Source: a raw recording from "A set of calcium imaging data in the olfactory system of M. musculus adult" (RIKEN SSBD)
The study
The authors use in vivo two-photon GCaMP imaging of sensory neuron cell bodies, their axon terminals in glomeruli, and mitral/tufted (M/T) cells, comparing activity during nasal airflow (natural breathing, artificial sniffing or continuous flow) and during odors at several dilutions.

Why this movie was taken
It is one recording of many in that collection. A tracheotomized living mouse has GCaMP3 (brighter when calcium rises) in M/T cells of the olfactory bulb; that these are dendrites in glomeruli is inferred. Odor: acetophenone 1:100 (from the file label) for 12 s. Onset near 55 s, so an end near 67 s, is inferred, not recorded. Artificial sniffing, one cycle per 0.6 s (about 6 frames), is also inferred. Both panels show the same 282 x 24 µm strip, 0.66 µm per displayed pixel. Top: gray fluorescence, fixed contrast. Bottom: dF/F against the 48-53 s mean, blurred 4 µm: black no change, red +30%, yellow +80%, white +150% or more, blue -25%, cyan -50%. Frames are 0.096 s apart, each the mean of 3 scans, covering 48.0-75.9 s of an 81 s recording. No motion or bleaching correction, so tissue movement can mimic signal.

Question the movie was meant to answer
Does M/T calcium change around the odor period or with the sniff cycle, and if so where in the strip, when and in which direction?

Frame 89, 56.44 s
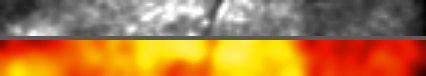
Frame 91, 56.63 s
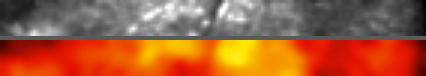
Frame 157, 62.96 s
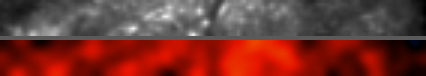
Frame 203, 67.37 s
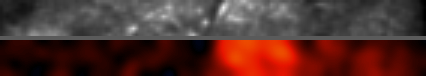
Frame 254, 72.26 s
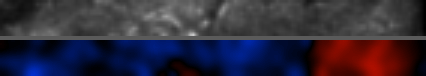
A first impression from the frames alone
A brief collapse of the strong neighbour during odor does not release the offset-type rise. Seen: the strong group falls to about 9% near 63.24 s and is again low at 66.31 s, yet the dim neuropil stays weak both times. At about 67.7 s it steps up while its neighbour still pulses to about 27%. Inference: the rise does not simply follow the neighbour's instantaneous calcium, which weakens fast lateral inhibition from this one neighbour. Slow inhibition, inhibition from glomeruli outside the strip, or altered sensory input fit better. GCaMP3 lag and the short lapses limit the test.

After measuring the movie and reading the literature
Offset rise does not follow neighbour's brief dips
In one mouse's smell-processing area, a patch of output-cell branches brightened at the end of the odor in 4 of 4 recordings, but showed no rise of that size in any of 6 brief weakenings of its strongly active neighbour during the odor; the cause is untested.

What cannot be settled comes first. Nothing here silences the neighbour, shows sensory input, records the odor valve or shows tissue beyond a 24 µm strip, and there is no no-odor control. The cause of the offset rise is untested.

What is seen: a patch of presumed mitral/tufted neuropil brightens when acetophenone ends, in 4 of 4 recordings of one field. The first reader's numbers hold. In the main movie the strongly responding neighbour falls to 9% at 63.25 s and 10% at 66.32 s while the patch reads 2% and 6%; near 67.7 s the patch reaches 23-24% with the neighbour at 26%. 'Collapse' is too strong: one sniff peak falls to about 70% of those around it, then a trough lasts about 0.3 s. Motion and spliced frames do not explain it.

Raw brightness is misleading. During odor 93-96% of the patch's variance is a linear copy of its surroundings, through scattered light or shared drive. With that removed, in a fit that leaves the lapses out, the patch changes by +1.2 to +7.6% in six lapses, by +16 to +27% at four odor ends, and by -1.0 +/- 6.1% in 34 ordinary cycles. No lapse and no ordinary cycle reaches the smallest offset rise, under four versions of the correction. Without correction the separation is poor: 7 of 34 ordinary cycles reach the smallest offset rise.

Four of six lapses match the neighbour's mean calcium in its first cycle after the last full pulse, and there the patch differs about threefold or more (+5.4 v +17 in movie 18; +1.2 and +1.6 v +24 in main). Injected full-size releases are recovered at 8-21%, quarter-size ones at 2-5%. So a full release is unlikely in main and movie 19, while single events in 18 and 20 do not exclude it, and a partial release is possible everywhere: all six lapse values are slightly positive. The left field was also brighter in all six lapses than at odor end, so only this neighbour was matched. In movie 18 the result depends on which pulse is called the last.

The reader's narrow inference, that the rise does not simply follow this neighbour's instantaneous calcium, is supported in this field. Slow inhibition, inhibition from many glomeruli, altered input, or no prior inhibition all remain.

Persistent OFF responses in mouse M/T glomeruli are already reported, with release from inhibition or cortical feedback suggested (PMC13066794); M/T suppression often accompanies reduced input (PMC8059884). Only the lapse comparison is left as new, and it is a small, mainly negative result. The source paper could not be read.

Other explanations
1. Fast full-size release tracking A's calcium alone: about 8%. Against: 0 of 6 lapses reach an offset-sized rise; the 4 matched lapses fail. For: small positive lapse values, lapses are partial, a threshold could remain unreached.
2. Slow or cumulative inhibition from A: about 22%. Lapses of 0.3-0.6 s cannot test it; in main and movie 19 B starts only 0.4 s after A's last full pulse, which argues mildly against.
3. Inhibition from many glomeruli, including the left field, released together: about 25%. For: left field is lower at offset than in all 6 lapses.
4. Altered sensory input or odor-delivery change at odor end: about 25%. Untestable here; PMC8059884 ties M/T suppression to reduced glutamate input.
5. B simply had little activity of its own during odor, nothing to release: about 15%. Corrected B is near baseline during odor.
6. Artefact of motion, splice or haze correction: about 5%. Motion and splices are excluded; correction shapes the lapse value (raw lapses go down, corrected ones slightly up), but the offset rise is visible uncorrected on the far side of a sharp border in 4 of 4 movies.

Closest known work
Nearest: PMC13066794 (opened, passages). Mouse M/T glomeruli and locust antennal lobe show persistent OFF responses, suppressed during odor, active after; release from local inhibition or cortical feedback is suggested. Same: OFF activity in M/T glomeruli for seconds. New here: only the comparison with single-sniff lapses of an adjacent group, not seen in the passages read.
PMC8059884 (opened, passages): M/T suppression usually accompanies reduced glutamate input. No lapse test seen.
PMC6367436 (opened, passages): strong lateral inhibition scarce, from about 5% of surrounding glomeruli. Optogenetic; no offset test seen.
PMC3578271 (opened, passages): juxtaglomerular OFF cells locked to odor end. Different cells.
PMC7335155 (not opened; abstract): antagonism in sensory neurons.
PMC5719977 (opened, keyword search empty). PMC4633092 not available.

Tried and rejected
In-odor pulses of B as its own activity: rejected, mostly a linear copy of surroundings. Raw A-B correlation: positive at sniff rate (0.79-0.82), uninformative about inhibition. After offset, slow A-B correlation is 0.75, 0.42, 0.47, -0.02, so B and A do not trade off there. Graded dependence of B on sniff strength over 41 cycles: none (Spearman -0.15, -0.02; p 0.35, 0.89). Texture projection: higher after offset in 3 movies, only weakly so in movie 20 (0.51-0.56 v 0.37 late odor, 0.65 early), too noisy for single lapses. Order of B step and A collapse by change point: B first in main and 19, A first in 18 and 20 (20 by 0.1 s), so no consistent order. Corrected: my first statement that lapse effects average zero; leave-out fits give +1.2 to +7.6. Regression on A absorbs inhibition linear in A, so only lapse-versus-offset contrast is used. Lapse set = the weak cycles below 0.8 of local peaks; that threshold was chosen by me.

